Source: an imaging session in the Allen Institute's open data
# The picture that lingers: late-firing cells in visual cortex and a mouse's one-way blind spot

This mouse was trained to lick whenever one photograph gave way to another. It did so quickly, yet it had a blind spot that worked in one direction only. When one particular picture appeared, it licked on 25 of 29 occasions. When that same picture was replaced, it licked on 4 of 29.

Its visual cortex saw those missed changes perfectly well. It also kept a trace of each picture. A small group of excitatory cells stayed quiet while their preferred picture was on the screen and fired in the grey gap afterwards. This echo was strongest after the picture whose departure the mouse overlooked, although just five cells in two higher areas made it so.

The late-firing cells are the firm result here. That they cause the blind spot is a guess, and some of the evidence goes against it.

## The circuit and the task

Primary visual cortex (V1) is the main cortical recipient of signals from the eye, relayed by the thalamus. It feeds a ring of higher areas, among them the lateromedial (LM), anterolateral (AL) and anteromedial (AM) areas. Excitatory neurons carry the traffic between them.

In this Allen Institute session, 1,038 excitatory cells were followed together through the calcium indicator GCaMP6f, about 11 times a second: 365 in V1, 307 in LM, 200 in AL and 166 in AM. Each area was viewed at two depths, about 170 µm ("upper") and 270 µm ("lower"). By depth alone, these are roughly the middle and the bottom of layer 2/3.

The mouse, a male nearly four months old, was head-fixed on a wheel and ran for 78% of the task. One of eight pictures, familiar from nine earlier sessions, flashed for 250 ms, followed by 500 ms of grey. It repeated until it changed, and a prompt lick then earned water. About one flash in 27 was left out, something the mouse had met in only one earlier session. Grey screen preceded and followed the hour of work, and a short film closed the session.

For 47 minutes the mouse reported 65% of changes and licked at only 3% of repeats. It began braking 150–180 ms after a change and licked at a median of 331 ms. Then it gave up, reporting 1 of the last 77 changes. That final stretch shows the same cells viewing the same pictures almost without licks or rewards.

## 1. Cortex identifies the pictures that the mouse misses

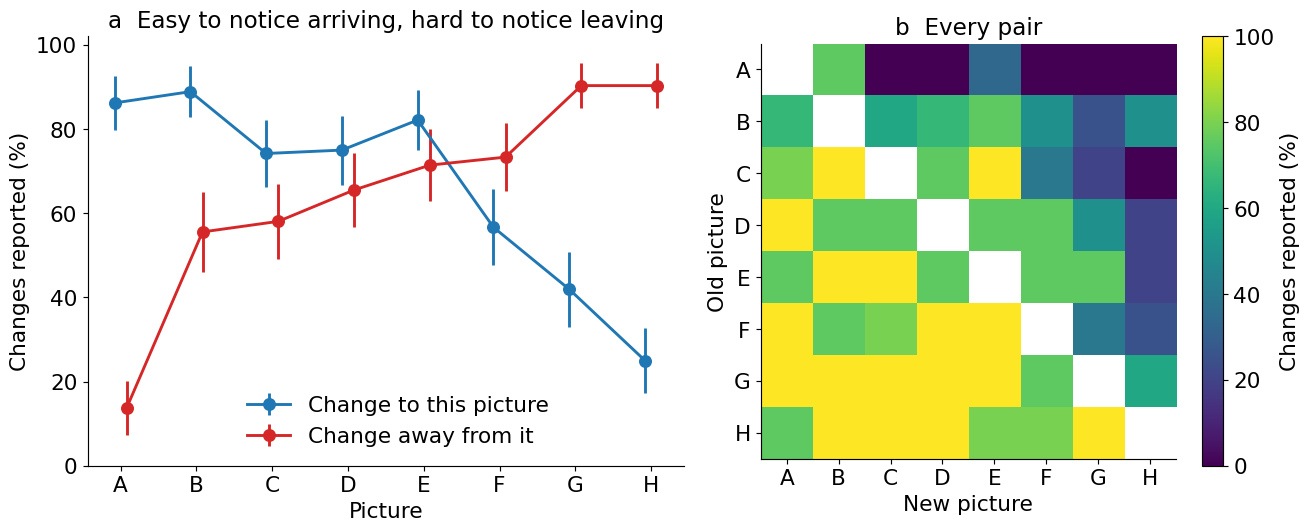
The pictures fall into a ranking, lettered here from A to H. Those near the top were easy to notice arriving and hard to notice leaving. H was the mirror image of A: the mouse reported 8 of its 32 arrivals and 28 of its 31 departures. With the ranking taken from other trials, it caught 89% of steps up and 43% of steps down.

Similarity between pictures cannot explain this, because two pictures are equally alike in either order. Nor can fatigue or running. Departures from A and H came at similar times in the session, at the same speed of 33 cm/s.

The cells were not confused. About a quarter of a second after onset, their pattern of activity identified the new picture on all 82 changes missed during the working period, including all 25 missed departures from A. V1 alone identified 94%. The failure therefore probably lies in how the activity is used. The mouse behaves as if it waits for an increase in something, instead of comparing one picture's identity with the last.

Direction-dependent errors are known in this task. A model built on synapses that weaken with use partly reproduces them, whereas a recurrent network that holds the picture in sustained activity does not (PLoS Computational Biology, 2021, PMC8480767).

## 2. A third of the reliable cells peak after the picture has gone

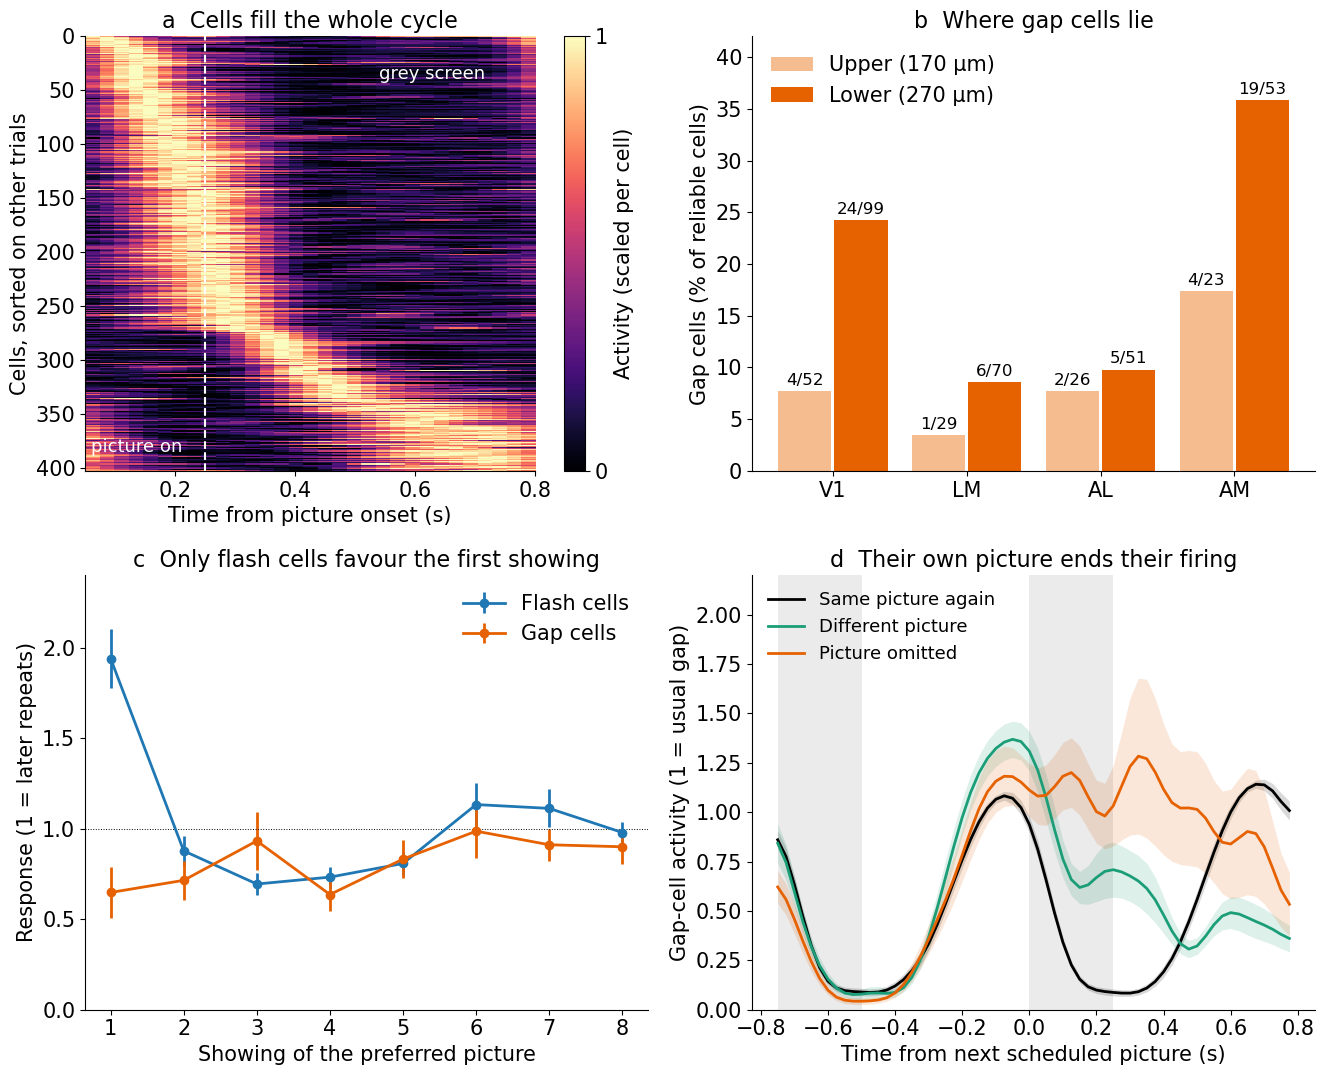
Some 403 cells had a response pattern that repeated well across separate sets of trials. They were highly selective: for 74%, only one picture drew more than half of the best response. Each also had its own moment, and together they covered the whole cycle of flash and grey (panel a).

The sequence is continuous, but it can be cut into three parts. The 270 "flash cells" peaked within 330 ms of picture onset. Another 68 peaked just after the picture vanished. The remaining 65, the "gap cells", peaked at least 270 ms into the grey. They make up 16% of the reliable cells and 6% of all cells.

Gap cells carry the identity of the absent picture. The typical one was eight times more active after its preferred picture than after the others. Uninterrupted grey screen drew only a tenth of that activity, so these cells do not simply like blankness. They were intermittent, giving a detectable calcium event in about one preferred gap in seven.

They were unevenly spread (panel b). Gap cells formed 30% of reliable cells in AM, 19% in V1, 9% in AL and 7% in LM, though each imaged patch may view a different part of the picture. They were commoner at the lower depth than the upper, 20% against 8%. Their preferences were lopsided too: 45 of the 65 preferred A, B or C, the three pictures whose departures the mouse missed most.

The slow fading of the indicator cannot produce a signal that rises during the grey. Nor does the signal come from the surrounding mesh of axons and dendrites. All 65 cells kept their late peak in their uncorrected fluorescence, and the picture-specific signal in that mesh was about a ninth as large.

Late activity has a precedent. In awake mice, a flashed grating produces a second, orientation-selective depolarisation in V1 that starts hundreds of milliseconds later and lasts about two seconds (PLoS Biology, 2015, PMC4537103). Gap cells may ride such a wave, although that one boosted responses to a matching grating, whereas a matching picture silences them.

## 3. Gap cells are switched off by their own picture

Flash cells adapted, but unevenly. On trials without licking, the first showing of a picture drew on average 1.9 times a cell's response to later repeats, and the drop was essentially complete by the second showing. A strongly adapting minority raised that average, and the median cell gave only 1.2. Gap cells did not adapt. Their first response was only 0.65 of the later level, or 0.82 when the mouse was running throughout (panel c).

What ended their firing is more revealing (panel d, where bands mark the picture slots). When their preferred picture came back, their mean activity fell to 9% of its level in the gap. When a different picture came instead, it stayed at 67%. The new picture was not simply driving them, since changes between two other pictures gave only 20%. When the flash was omitted, they carried on at 109%. The median cell persisted less, but the order was the same: 4%, 37% and 52%.

The trace weakened but lasted through an omission. The population's calcium events still identified the previous picture on 46% of omissions at 0.65–0.95 s after it had vanished, and on 24% at 0.95–1.25 s, against 13% by chance. The picture then returned, so the trace's full lifetime is unknown. Running, pupil size and eye position did not identify the picture during omissions.

A cell that fires after a picture, and is silenced by that picture's return, behaves as if it sees a negative afterimage. A picture may adapt the visual pathway, so that plain grey then acts as a faint reversed copy. Showing the picture again would cancel that copy, while an unrelated picture would leave much of it standing. Rebound from picture-specific inhibition within cortex would look similar. Both mechanisms are guesses, and neither requires the mouse to be actively remembering anything.

## 4. A few cells leave a strong echo of the picture whose departure is missed

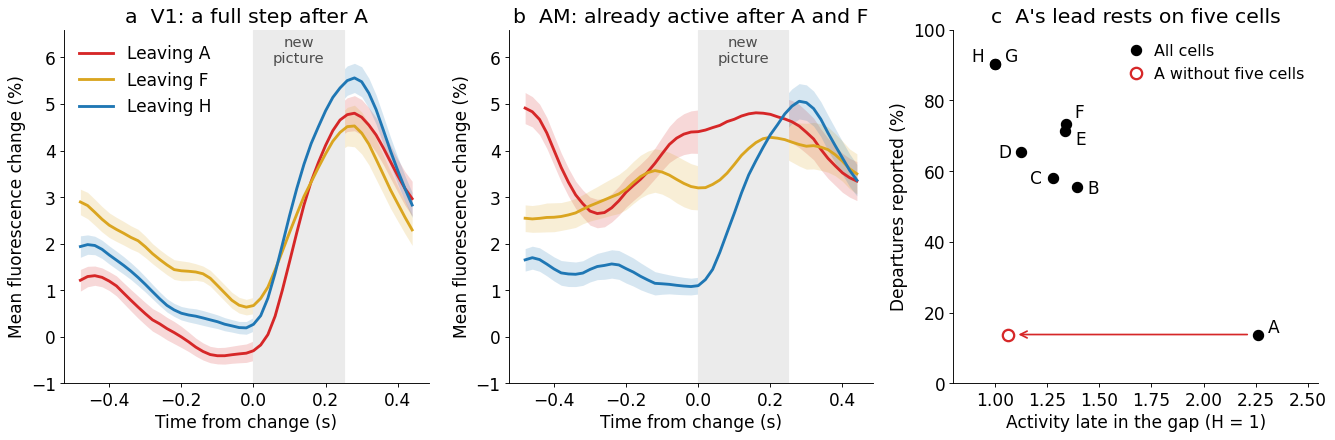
V1's average gave no hint of the blind spot. At 100–200 ms into a new picture, its cells' mean fluorescence had stepped up by 3.3 percentage points when the old picture was A and by 3.5 when it was H. AL was equally indifferent.

AM behaved differently. After A, its activity climbed during the grey and was already high when the new picture arrived. The step was 0.5 points after A and 2.4 after H. LM went the same way, with 1.3 against 3.1. AM reached much the same peak in both cases, so what differed was the starting level.

Across the eight pictures, more late-gap activity in the whole population went with fewer reported departures (panel c; correlation −0.94). A left 2.2 times as much activity as H. Activity during the flash itself was a weaker guide (about −0.5, within chance).

Licking and reward do not explain the relation. Gap activity measured after the mouse had quit matched its earlier errors just as closely (−0.95). AM's steps in that late period also ranked an earlier hit above an earlier miss 76% of the time, where V1's managed 52%, about chance.

A tempting reading is that some downstream circuit triggers a lick when summed activity in the higher areas jumps. A lingering echo would raise the floor and hide the jump. On this view, activity that persists through the delay hinders the memory task it might be expected to serve.

Four results weigh against it. First, five cells supplied 95% of A's lead over H, and without them the correlation fell to −0.2. Three were gap cells in AM, where they made up 61% of the raised floor. The largest contributor was an LM cell that fired just after A vanished. Second, AM's step was almost as small after F (0.7) and G (0.9), whose departures the mouse reported 73% and 90% of the time. Third, AM's small step largely reflects old calcium signal fading as new signal arrives. Allowing for this cut its 76% to 61%, within chance. Fourth, for a given picture, a stronger echo on one trial did not make a miss more likely.

The echo may therefore only mark pictures with some other potent property, such as high contrast. Nor is V1 unrelated to the decision. Its step was about a quarter larger on hits than on misses, although the mouse was already starting to brake at that time.

## 5. A skipped flash makes an old picture look partly new

Omissions excited only 2–4% of cells, depending on the criterion. About half of these were gap cells, whose firing had simply gone uninterrupted. Such cells could easily be mistaken for detectors of a broken expectation. A class of inhibitory neurons, the VIP cells, is known to ramp up during omissions in this task (eLife, 2020, PMC7043888), but little of the kind appeared among these excitatory cells.

The larger effect came one flash later. While the mouse was working, V1 stepped up by 1.0 point for an ordinary repeat, 2.0 for the same picture after an omission, and 2.9 for a true change. Allowing for fading calcium signal, an extra 750 ms of grey restored a third to a half of what repetition had removed.

The mouse followed the same order. It licked at none of 83 omissions, but at 35% of the flashes just after one, between its 3% for repeats and 65% for changes. These mistaken licks came at the usual 331 ms. The pattern is known from other mice, and fits synapses recovering from depression (PMC8480767). It suggests that the animal responds to a jump in activity. Against the simplest version, the jump after an omission was no larger when the mouse licked than when it did not, in any of the four areas. The picture mattered more: A's return drew 13 licks in 17 chances, and H's none in 17.

## 6. A few upper V1 cells start first, and lower AL follows in a tight volley

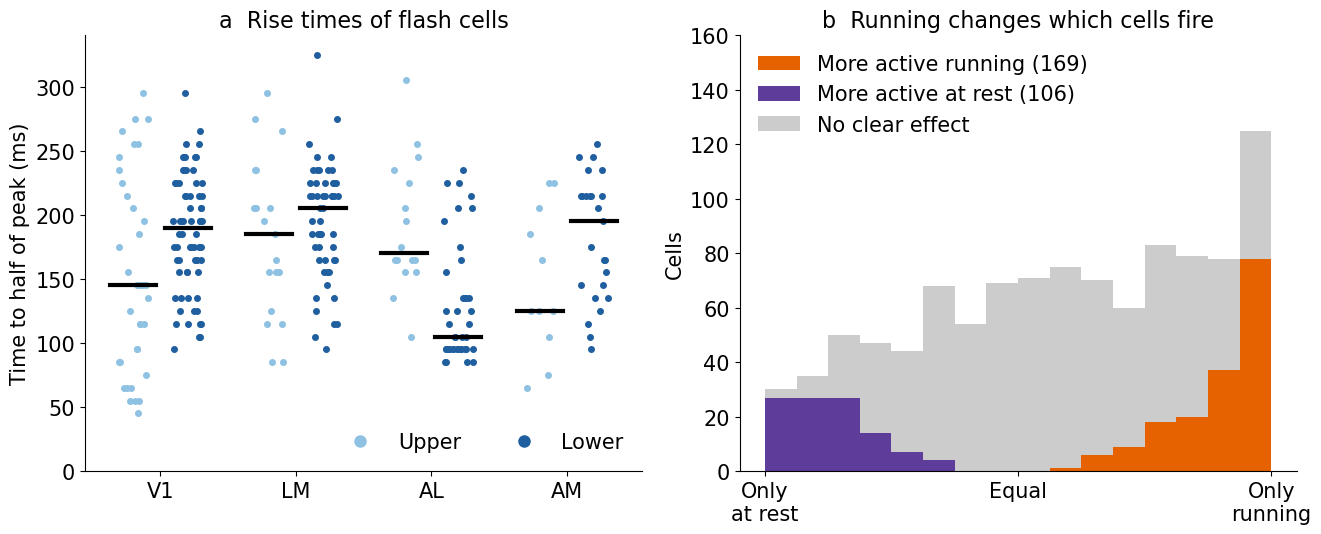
Flash cells reached half of their peak at a median of 175 ms, with most between 95 and 245 ms (panel a). Their order was stable across separate trials (correlation 0.75). Of the ten earliest cells, eight lay in upper V1.

Beyond that, timing did not follow the hierarchy of areas. Lower AL was fast as a group, with a median of 105 ms, against 190 ms in lower V1 and 205 ms in lower LM. Upper V1 was widely scattered, with a median of 110–145 ms depending on the measure, and upper AM's few cells were similarly quick. In lower AL, 31 of 41 flash cells were halfway up by 150 ms, when braking was only beginning. In lower V1 only 14 of 68 were.

A timing offset between the imaged sites does not explain this, because upper AL, scanned simultaneously, took 170 ms. Nor do response size and preferred picture: lower AL led other cells by about 45 ms on average, with or without allowing for them. Its cell bodies covered about 50% more area than those elsewhere, so this site may lie in a different layer.

These times reflect how abruptly a cell fires as well as when it starts. Lower AL may turn the earliest input into a brief burst, while many V1 cells build up through the flash. Much of that slower V1 activity arrives too late to have started this mouse's response.

## 7. Running changes which cells fire

In the last 18 minutes of the task the mouse alternated between running and resting, and licked only occasionally. Running made 169 cells (16%) more active and 106 (10%) less active, where chance would give about 26 of each (panel b). For many of these cells the effect was close to a switch. The typical enhanced cell was 13 times more active during running, and the typical suppressed cell fell to a seventh, though singling out clear cases inflates such ratios. Gap cells sided with running, 24 enhanced against 3 suppressed.

Overall, running multiplied activity by 2.3 in V1, 1.9 in LM, 1.7 in AL and 1.5 in AM. On a plain grey screen the factor was only 0.9–1.3. Running therefore mainly amplified what the pictures evoked, echo included. When the mouse stopped to drink, V1 activity fell briefly to 23% of its level before the change. After misses, when it ran on, V1 stayed at 105%.

Locomotion is known to strengthen visual responses, probably through changes in local inhibition, though the exact circuit is disputed (eLife, 2016, PMC5030095). Here the pupil also widened and the eye shifted during running. Allowing for both left a factor of 1.7 in V1 and little in AM. Part of the effect probably reflects arousal, or a slightly different view of the picture.

## 8. Most cells respond, but a few dominate the signal

Just 57 cells produced half of all the calcium activity during the task, or about 150 if large and small events count equally. Even so, 855 cells (82%) showed some relation to the flashes, often a faint one that could partly come from the surrounding mesh. A further 106 ignored the task but responded consistently to the film. The film drove the population 1.7 times as strongly as the task did, with the mouse running in both.

That leaves 77 cells (7%) that followed nothing shown, 10% of the upper cells and 5% of the lower. This is a low estimate: judged by distinct calcium events alone, only half of the cells followed the task and a quarter followed nothing. The 77 were alive, giving about 0.8 events a minute against 2.0 for task-related cells. Their activity more than doubled during the film without locking to its scenes. Many are probably selective cells whose stimulus never appeared, since one 30-second film recruited about half of the cells that the task had left unmoved.

## What this session adds

In this mouse, each familiar picture set off its own sparse sequence of excitatory cells, whose trace could outlast it by a second or more. The early members, taken together, adapted and so marked a change. The late members, commonest in lower AM and lower V1, did not adapt and were silenced by the picture's return. One animal, eight pictures and one patch of each area cannot show that those late cells steer behaviour. The idea does make a prediction: silencing the higher areas only during the gap should make departures from A easier to notice.

